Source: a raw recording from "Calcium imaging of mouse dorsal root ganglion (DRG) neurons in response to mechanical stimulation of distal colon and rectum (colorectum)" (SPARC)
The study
The authors image whole dorsal root ganglia (DRG), ex vivo and still connected to the colorectum, while stimulating the colorectum mechanically (distension, mucosal shear) and chemically, to characterise the afferents and locate them in thoracolumbar and lumbosacral DRG.

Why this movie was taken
It is one of many routine recordings across mice, ganglia and stimuli, not chosen for what it shows. It is an L5 DRG from mouse 20200609 (female, 19.7 weeks, zymosan group). VGLUT2 sensory neurons express GCaMP6f (brighter when calcium rises). The stimulus, read from the file name, is fluid flow along the colorectal lining; onset times are not recorded. Only a small share of the neurons serve the colon. Widefield; 175 frames, one in 12 of 2100, over about 35 s (timed from this mouse's other recordings), so brief events can be missed. Scale unknown. Top: fluorescence as deposited, reduced in size. Bottom: same field, aligned, each spot's rise over baseline relative to its surroundings (black none, white 4%), lightly smoothed; it hides field-wide changes, and focus shifts, movement or debris can light it up. Rings or crescents there when tissue shifts are probably dust on the optics.

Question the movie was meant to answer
Do any neurons in this ganglion change their calcium signal during mucosal shear, and if so, where and when?

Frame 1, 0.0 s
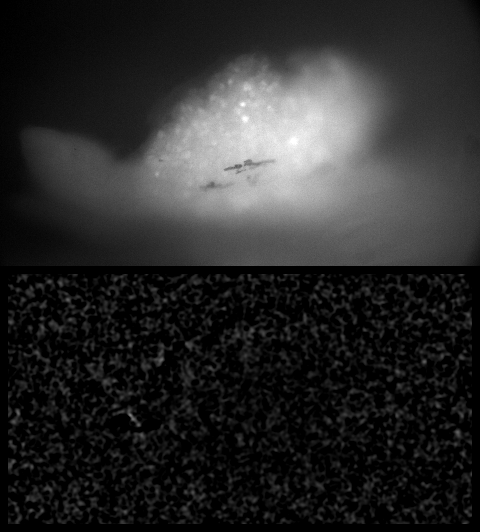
This is an L5 dorsal root ganglion, a cluster of sensory cell bodies whose axons each split, one branch running to a peripheral target and the other toward the spinal cord. In a colorectal afferent, flow across the mucosa would deform the nerve ending and open mechanically gated channels. If the resulting spikes reach the ganglion and invade the soma, calcium enters through voltage-gated channels and GCaMP6f brightens. The test is whether shear does this in any VGLUT2 neuron. Most L5 neurons serve skin, muscle and other targets. In an earlier GCaMP6f survey of this preparation, 91% of 791 colorectal afferents lay in L6, 8% in S1 and only seven cells in L5, all of them high-threshold stretch afferents rather than shear-sensitive ones (PMC6513768), so no responder would be unsurprising. This mouse is from the zymosan group; in other work, zymosan lowers the share of mechanically silent colorectal afferents (PMC6288476), which could add responders.

At this moment the ganglion looks quiet. Individual somata are resolved along its upper, left-hand flank, while the rest is blurred by out-of-focus tissue. A few cells are brighter than their neighbours, but the rise map shows no matching signal there, so this probably reflects more indicator or higher resting calcium rather than firing. The clearest mark in the map is a thin streak near the cleft beside the ganglion, with fainter spots just off the upper flank; all lie away from resolved somata and more likely reflect slight tissue movement.

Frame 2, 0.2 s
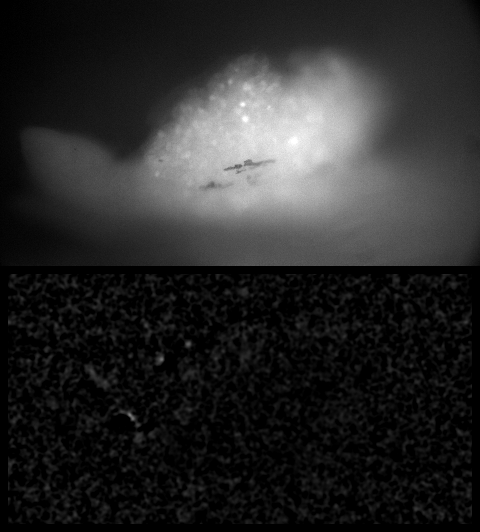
No neuron in the ganglion has visibly responded in this first 0.2 s. The resolved somata along the upper flank keep their brightness, and the rise map shows no soma-sized signal over them. GCaMP6f can rise within about a tenth of a second of a spike burst, so a strong response already under way should have begun to show. Weak firing, or firing in the blurred, deeper cells, could still be missed, and shear may not have started.

Two small spots do appear in the map, but they lie along the outer margin of a thin, faint sheet of tissue, probably the ganglion's sheath, just beyond the resolved somata. No cell bodies are resolved there, so they are unlikely to be afferents firing, and slight movement of the sheath probably explains them. The streak at the cleft has become a crescent around a dark patch, a gain on one side matched by a loss on the other. That pairing supports tissue shifting in the cleft.

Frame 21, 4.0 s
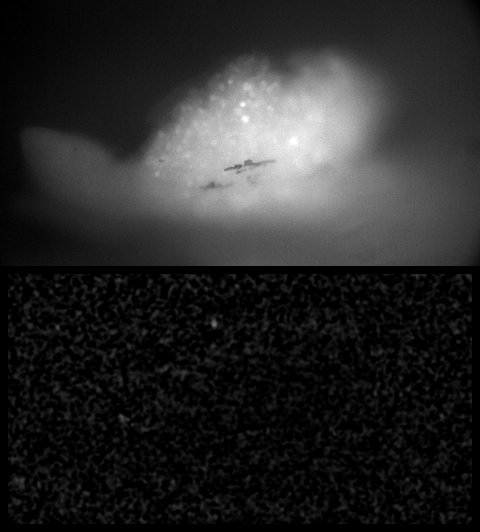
No neuron has visibly responded by 4 s. The resolved somata along the upper flank hold their brightness, and none has a lasting soma-sized signal in the rise map. GCaMP6f takes a few hundred milliseconds or more to decay, so sustained firing in these cells should have shown up. Single spikes or activity in deeper, blurred cells could still escape detection. Either shear has not begun, or these neurons do not serve the stimulated mucosa or are not driven strongly enough by flow.

The compact spot present from about 2.4 s lies just beyond the ganglion's upper edge and creeps farther from it by 4.0 s. A soma would stay in place while its calcium rose and fell, so this is probably a drifting particle. Of the two earlier spots, the one nearer the apex slides outward and fades by about 1.6 s, as a particle could. The other, at the sheath off the upper-left flank, stays put, is strongest at 1.4–2.0 s and fades together with the cleft crescent. That shared timing fits tissue edges shifting and settling back rather than calcium falling in a cell.

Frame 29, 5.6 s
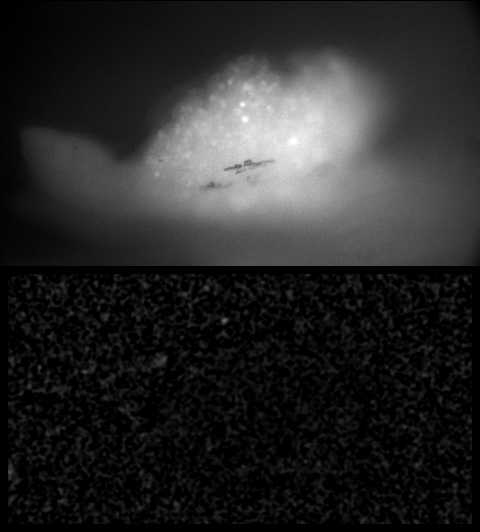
No neuron in the ganglion has visibly responded by 5.6 s. The resolved somata along the upper flank, including the brightest ones, hold their intensity, and the rise map shows no lasting soma-sized signal over any of them. Their steady brightness through this interval supports the earlier reading that it reflects indicator level or resting calcium rather than a shear-evoked burst. If flow has already begun, it is not driving these cells hard enough to detect; without an onset time, this could still be baseline.

The compact spot beyond the upper edge keeps moving, now mainly along the ganglion's margin, which strengthens the case for a drifting particle. A softer patch, hinted at from 4.6 s and clearer by 5.4–5.6 s, lies off the upper-left flank at the edge of the sheath, the same place that lit up during the first 2 s. Its return to one spot where no cell body is resolved argues against drifting debris and suggests the sheath's edge is shifting slightly. The faint streak at the cleft flickers without building, as small tissue shifts would produce.

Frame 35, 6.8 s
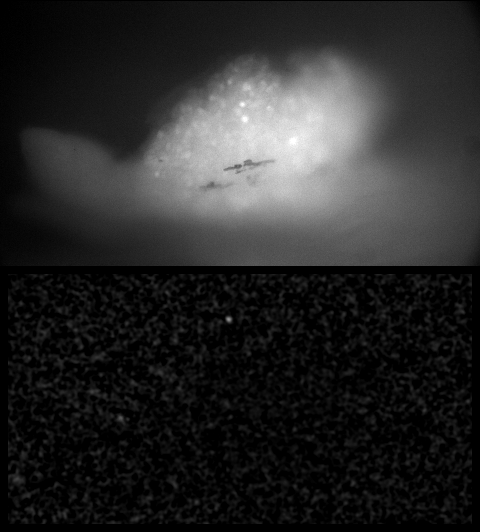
The ganglion still shows no detectable neuronal response by 6.8 s. The resolved somata along the upper flank, including the brightest ones, keep their intensity, and none gains a soma-sized signal that persists in the rise map. Either flow has not started, or it is not evoking enough spikes in these somata to raise their calcium visibly. Weak activity in the blurred cells remains possible.

The compact spot just outside the upper edge is now brighter, but it has also kept creeping along the margin toward the ganglion's apex. A neuron's calcium could rise this slowly, but its soma would not travel, so a particle coming into better focus is more likely. The soft patch off the upper-left flank fades by about 6.4 s, just as the cleft streak gives way to a small faint spot on the cleft's other side. Both changes lie at tissue boundaries where no soma is resolved, and their shared timing points to a small tissue shift rather than to debris or firing.

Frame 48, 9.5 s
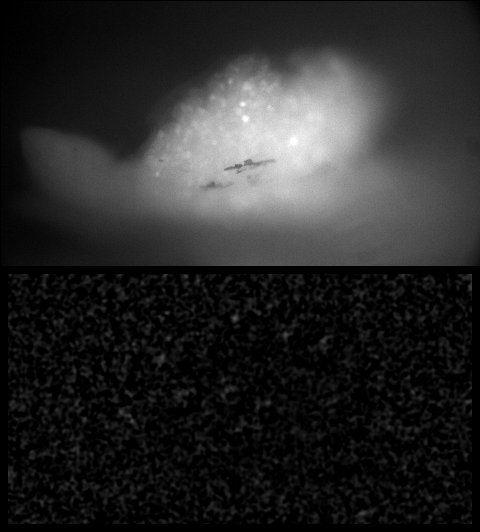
The ganglion still shows no convincing neuronal response by 9.5 s. The resolved somata along the upper flank, including the two brightest, keep their intensity, and none gains a lasting soma-sized signal. The brief faint specks over the ganglion at 9.5 s are no stronger than the map's flicker. Either flow has not begun, or it is not driving these cells hard enough to detect.

From about 7.0 to 9.1 s, two weak patches persist, one off the upper-left flank and one at the cleft. They could pass for calcium transients lasting 2 s, but neither matches a resolved soma, and both appear together with a streak beside the neighbouring lobe. The flank patch also sits about two cell diameters nearer the ganglion than the one at 5.6 s, and by 9.5 s both patches have faded while the outer position lights up again. A signal that swaps between two places as the cleft changes fits tissue movement better than firing.

The spot near the apex drifts on and dims, as a particle leaving focus would.

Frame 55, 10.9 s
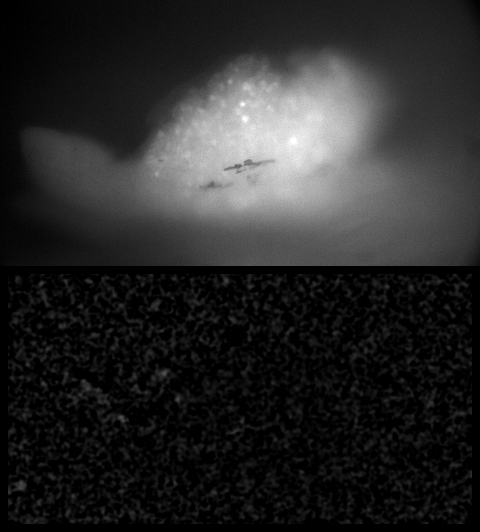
No neuron shows a convincing shear-evoked response by 10.9 s. The resolved somata along the upper flank, including the brightest cells, hold their intensity, and none gains a signal that lasts. If flow is already moving across the mucosa, it is not driving these cells hard enough to raise their calcium detectably.

The best mimic of a transient is again the patch off the upper-left flank. It stays at its outer position from 9.5 to 10.5 s, as a soma would, but no cell body is resolved there. By 10.9 s that position is dark and the inner one, about two cell diameters closer to the ganglion, is lit instead. A fading calcium signal would not reappear next door, so a small shift of the sheath is more likely.

At 10.9 s several faint patches appear together, near the flank, the cleft and the neighbouring lobe's edge, which also points to movement. One speck overlies the flank's cells, but only briefly, so it is not yet evidence of firing.

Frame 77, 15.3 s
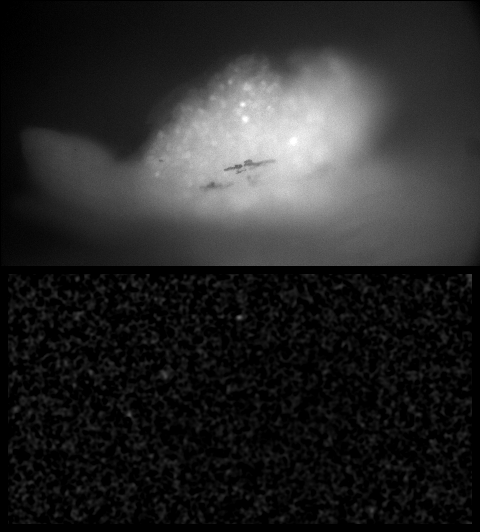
The ganglion still shows no convincing neuronal response to shear by 15.3 s. The resolved somata along the upper flank, including the brightest, hold their intensity, and none gains a lasting signal. The speck over the flank's cells at 10.9 s does not recur, so it was probably flicker rather than the start of a calcium transient. Either flow has not begun or these afferents are not driven hard enough to detect; weak firing in blurred cells remains possible.

A compact spot near the apex, seen from 13.1 s, most resembles a small responding soma, but it creeps along the margin through 15.3 s. It is probably a drifting particle, perhaps the earlier one returning to focus.

The patch off the upper-left flank is at its outer position at 12.9 s, switches to the inner one by 13.3 s and is strongest there at about 15 s. The cleft spot appears with that switch and both weaken by 15.3 s, which again supports slight movement of tissue edges. A diffuse signal near the ganglion's opposite margin is limited to about 12.9–13.3 s. In its middle frame, ganglion and neighbouring bath together dim by almost 1%, so it probably reflects a brief illumination or focus disturbance, not neurons.

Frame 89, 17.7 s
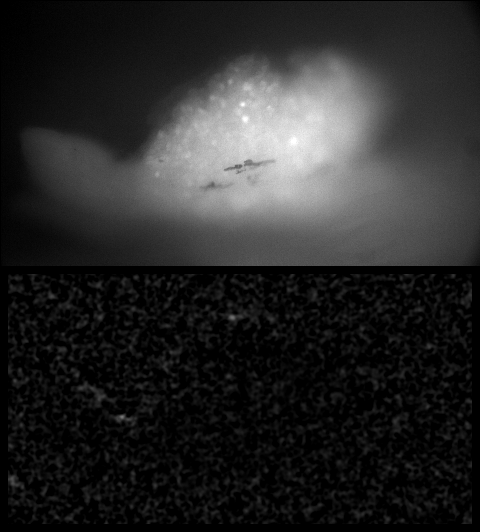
No neuron shows a convincing shear-evoked response by 17.7 s. The resolved somata along the upper flank, including the brightest, hold their intensity, and none gains a lasting signal in the rise map. Either flow has not begun or it does not drive these cells enough to raise soma calcium detectably; weak firing in the blurred cells still cannot be excluded.

The strongest changes instead follow tissue edges. A thin streak at the cleft appears at 15.7 s, breaks up, then returns at 16.9 s, and by 17.7 s the signal extends along the neighbouring lobe's margin. The patch off the upper-left flank also comes and goes, strongest when the streak is present. This shared, repeated timing without matching somata strengthens the case for slight tissue movement, perhaps from bath flow, over independent calcium transients.

The small spot near the apex persists but keeps creeping along the margin, as a drifting particle would and a soma would not.

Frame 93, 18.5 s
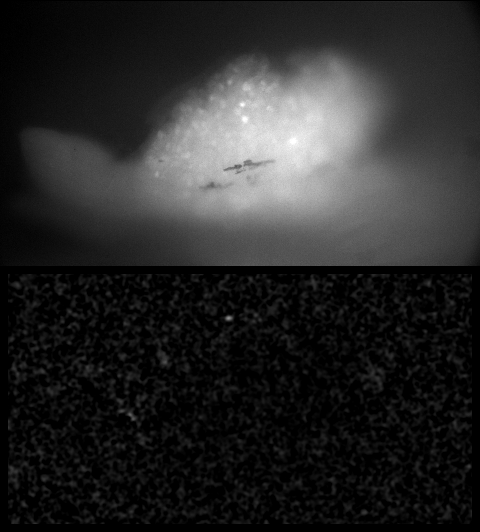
No neuron shows a convincing shear-evoked response by 18.5 s. The resolved somata along the upper flank, including the brightest cells, keep their intensity, and none gains a lasting signal. Either flow has not begun or it still evokes too little somatic calcium entry to detect in these cells; the blurred cells remain uncertain.

The ganglion's edges change instead. A diffuse patch at the margin opposite the resolved flank, just rising at 17.5 s, strengthens steadily through 17.9–18.5 s. It is about three to four times as wide as a resolved soma and lies on blurred, sloping tissue, so it could be a deep neuron out of focus, but a focus change there is at least as likely. At the cleft, the lobe-edge signal fades by 18.3 s and a short streak returns at 18.5 s, slightly displaced. The weak patch off the upper-left flank grows at its outer position at that same time, which again couples these two edges and favours tissue movement over firing.

The compact spot brightens but keeps creeping outside the ganglion, away from the apex, as a particle would.

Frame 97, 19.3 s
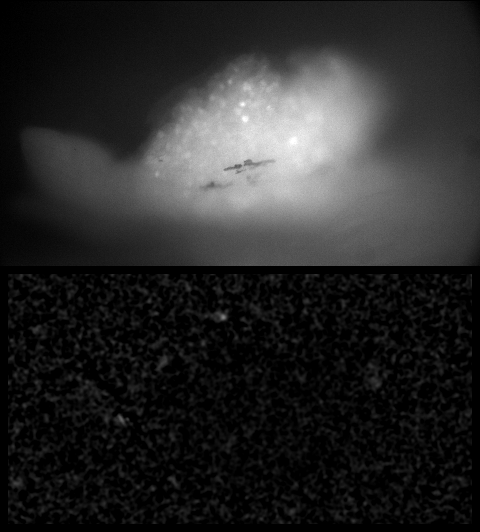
The ganglion still shows no convincing neuronal response to shear by 19.3 s. The resolved somata along the upper flank, including the brightest cells, keep their intensity, and none gains a lasting signal in the rise map. Either flow has not begun, or it evokes too few somatic spikes to detect.

The diffuse patch at the opposite margin is the hardest to dismiss, because it has now lasted more than a second and is clearest at 18.9–19.1 s. A blurred, deeper neuron could give such a signal, but the patch is broad, lies on the ganglion's sloping edge and overlies no resolved soma. The patch off the upper-left flank also tightens at 18.7–19.1 s and then weakens, so a small focus change or tissue movement affecting both edges is still more likely.

The cleft streak breaks up by 18.9 s and returns as a short mark at 19.3 s, again fitting movement. The particle outside the ganglion keeps creeping away from the apex.

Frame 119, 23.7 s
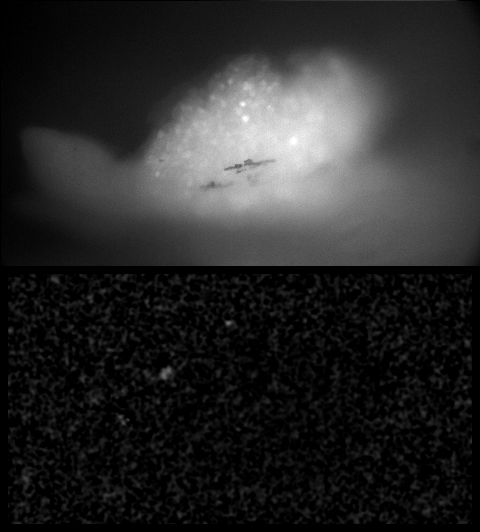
The ganglion shows no convincing neuronal response to shear by 23.7 s. The resolved somata along the upper flank, including the brightest cells, hold their intensity, and none gains a lasting signal in the rise map. If flow has begun, it evokes too little calcium entry to detect in these cells.

The strongest signal is the patch just off the upper-left flank. It stays weak and nearly fixed at its outer position through 22.9 s, as a soma would, but by 23.7 s it is brighter and about two cell diameters closer to the ganglion, the same inner place that lit up near 8 and 15 s. A neuron's calcium can jump but its soma cannot, so a shift of the sheath is more likely.

The diffuse patch at the opposite margin dips near 19.9 s, peaks again around 20.9 s, weakens by 21.9 s and lingers faintly until about 23 s. It therefore lasts some 5 s. A blurred neuron could behave this way, and this is the one signal over ganglion tissue that I cannot assign, but with no visible soma and a rise of only about 1%, a focus change remains likelier. The cleft signal only flickers, and the particle now creeps back toward the apex.

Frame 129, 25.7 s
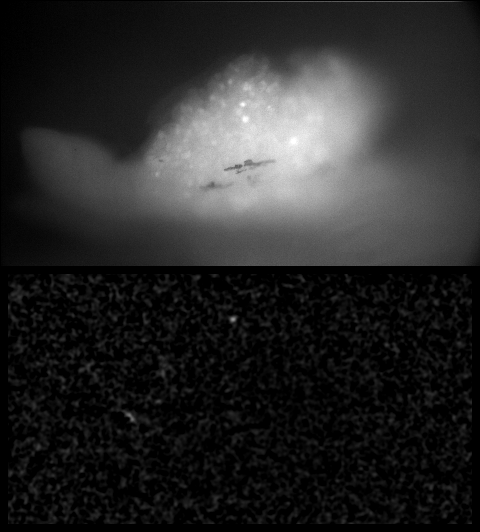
The ganglion still shows no convincing neuronal response to shear by 25.7 s. The resolved somata along the upper flank, including the brightest cells, hold their intensity, and none gains a lasting signal in the rise map. Either flow has not begun, or it evokes too little calcium entry to detect in these cells.

The patch off the upper-left flank is again the closest mimic of a firing neuron. It stays fixed at its inner position from 23.5 s, brightens at 24.9–25.3 s and is almost gone by 25.7 s, a time course a brief GCaMP6f transient could follow. But its gain is paired with a loss of similar strength at the outer position, as when an edge moves, and no soma is resolved at either place. The cleft streak also strengthens just as the inner patch vanishes. A small shift of the sheath and cleft is therefore the better explanation. The particle keeps creeping toward the apex.

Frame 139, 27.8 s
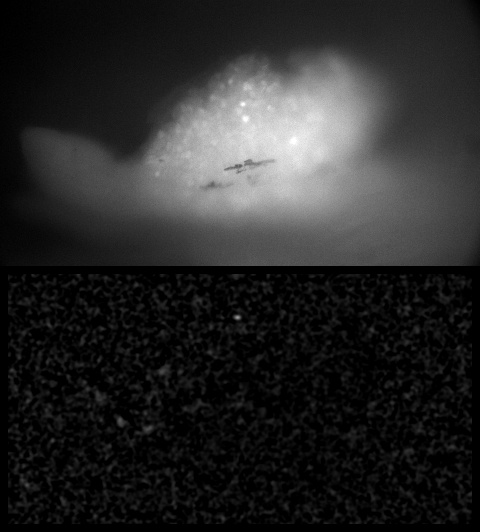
No neuron shows a convincing response to shear by 27.8 s. The resolved somata along the upper flank, including the brightest cells, hold their intensity, and none gains a lasting signal in the rise map. With no onset time, this could be baseline, or flow that evokes too few somatic spikes to detect.

The cleft streak persists, weakening, to about 27.0 s and is replaced from 27.4 s by two faint compact spots, clearer at 27.8 s. One lies on the cleft's other side. The other sits at the ganglion's lower-left edge, close enough to resolved somata that a weak calcium rise there cannot be dismissed. It reaches only about 1%, however, matches no distinct cell, and appears together with the cleft spot, as slight movement would produce.

The patch off the upper-left flank supports that reading. It sits at its outer position while the streak is present, from 25.9 to 27.0 s, and moves to its inner position at 27.4 s, just as the streak gives way to the spots. Tissue edges shifting together would do this; a fixed soma would not. The particle still creeps toward the apex.

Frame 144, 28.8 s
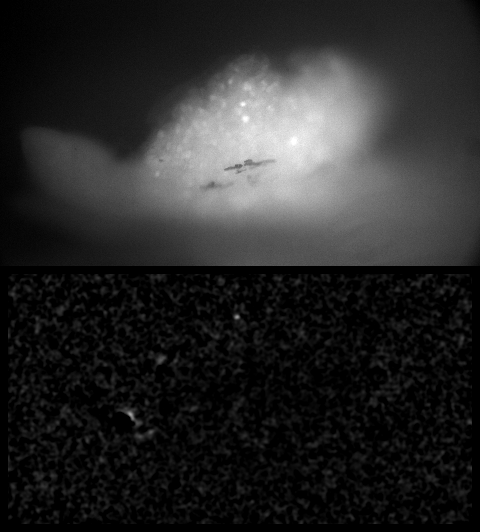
The ganglion still shows no convincing neuronal response to shear by 28.8 s. The resolved somata along the upper flank, including the brightest cells, hold their intensity, and none gains a lasting signal in the rise map. If flow is under way, it evokes too little somatic calcium entry to detect here; weak firing in blurred cells remains possible.

The tissue seems to have shifted instead. The spots in the cleft and at the lower-left edge fade together by 28.4–28.6 s. A bright crescent around a dark patch then appears at the cleft by 28.6 s and strengthens by 28.8 s, when a longer mark forms beside it along the lower-left edge, displaced outward from where the earlier edge spot lay. That paired gain and loss fits tissue moving, and the displacement makes the weak calcium rise I left open at the lower-left edge less likely. The patch off the upper-left flank fades at 28.4 s and reappears slightly farther from the ganglion, at its outer position, which also favours movement over a fixed soma. The particle near the apex barely moves.

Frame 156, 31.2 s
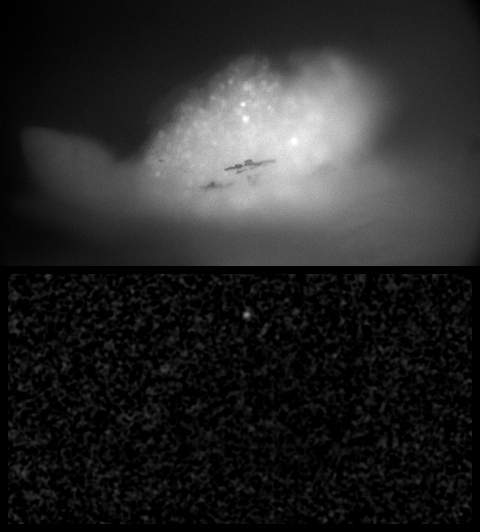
The ganglion still shows no convincing neuronal response to shear by 31.2 s. The resolved somata along the upper flank, including the brightest cells, hold their intensity, and none gains a lasting signal in the rise map. If flow is under way, it evokes too little somatic calcium entry to detect here.

The tissue instead seems to settle back. The crescent at the cleft is strongest near 29.0 s and shrinks until it is nearly gone by 30.8 s. A calcium transient could fade over such a time, but the dark patch inside the crescent fades with it, as expected if the tissue returns to its earlier position. The mark at the lower-left edge also peaks near 29.0 s and fades over the next second, giving no further support for firing there.

The patch off the upper-left flank holds its outer position alongside the crescent, briefly outlasts it, and then almost vanishes between 30.8 and 31.2 s. No soma is visible there, and its rise and loss with the cleft signal favour movement. The particle resumes creeping and brightens beside the apex; its travel still argues against a soma.

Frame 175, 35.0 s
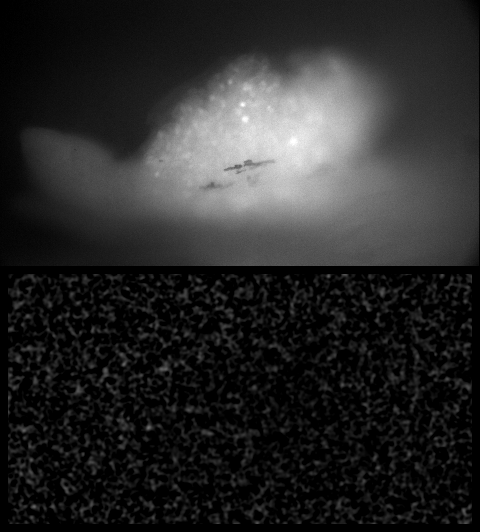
The recording ends at 35.0 s with no convincing neuronal response to shear. The resolved somata along the upper flank, including the brightest cells, hold their intensity apart from a gradual dimming of about 2% that all of them share over the recording, probably bleaching or lamp drift. None gains a lasting signal. The map's flicker is coarser across the whole field in the last frame, bath included, so the faint specks over the ganglion there are not evidence of firing.

The signals at the tissue edges continue without becoming neuronal. The cleft streak returns faintly from 31.4 to 33.0 s, as slight movement would produce. The patch off the upper-left flank recurs at its inner position, clearest at 33.8–34.4 s, and a faint spot returns with it at the lower-left edge, the same pairing seen near 28 s. The particle beside the apex is lost soon after 32.6 s, probably by leaving focus.

Shear therefore evoked no detectable calcium rise in the resolved L5 neurons, if flow occurred during the recording. This fits other work in which the few L5 colorectal afferents found were high-threshold stretch afferents, not shear-sensitive ones (PMC6513768), but weak, brief or deep responses could have been missed.

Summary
A colorectal afferent would convert mucosal flow into spikes at its ending. If these invade its soma in the ganglion, calcium enters and GCaMP6f brightens. Over 35 s, this L5 ganglion showed no convincing response of that kind. About 150 soma-sized spots, most of them along the upper flank, dimmed together by about 2%, as bleaching or lamp drift would cause. None of the brighter ones rose more than about 1.5% above that shared trend, and none gained a lasting signal in the rise map. A responding neuron is not subtle in such data: in an L6 ganglion of another zymosan mouse given shear, one soma rose by about 10% from 26 s and stayed up.

The signals that did appear lay mainly at tissue edges or outside the ganglion. A compact spot beyond the apex crept back and forth along the margin for much of 2.4–32.8 s, as a particle would and a soma would not. A patch off the upper-left flank, on a thin sheath, switched between two places about two cell diameters apart, the outer tending to light with a streak or crescent at the cleft and the inner with a spot on the cleft's other side. Both marks alternate in the same places in two other recordings of this ganglion, one of them probably distension, so tissue movement explains them better than a response to shear. A diffuse patch at the opposite margin lasted from about 17.5 to 23 s and matched no visible soma; a focus change is likelier than a blurred neuron, but not proven.

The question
No resolved neuron visibly changed its calcium during this recording, so there is no responder to place or time. The movie answers the question only partly. The frames at 0.0, 6.8, 17.7, 25.7 and 35.0 s show the same flank somata at steady brightness, with the map's distinct spots lying off them. This argues against strong, sustained responses in those cells, and the shared dimming leaves no sign of a net rise across the ganglion. It does not exclude single spikes, brief events between sampled frames or activity in the blurred bulk of the ganglion. Without an onset time, I cannot show that shear occurred, and much of the recording may be baseline. A true negative would be expected: in earlier work only seven of 791 colorectal afferents lay in L5, and all were high-threshold stretch afferents (PMC6513768). A second shear recording of this ganglion, labelled as another layer, also showed no responder.

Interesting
1. A few somata stay far brighter than their neighbours. The steadiness is clear; the cause is not. They may express more indicator, hold higher resting calcium or be damaged. Imaging at a calcium-independent excitation wavelength, then adding a depolarising or viability test, would separate these.

2. The resolved cells show no obvious spontaneous transients, although the mouse is in the zymosan group. In other work, zymosan lowers the share of mechanically silent colorectal afferents (PMC6288476). Silence here could mean that few cells are colorectal or that sensitisation needs a stimulus to appear; 35 s is short, so confidence is low. Longer baselines in retrogradely labelled colon neurons, with controls, would test it.

3. Dark, elongated marks over the ganglion persist in every frame shown. They keep their place relative to the cells in other recordings of this ganglion and shift with them, while true dust rings stay fixed in the field even when another ganglion is imaged. The marks therefore probably sit on or in the tissue: pigment cells or vessels in the capsule, or debris stuck to its surface. They might mask neurons beneath. Brightfield imaging and histology would decide.

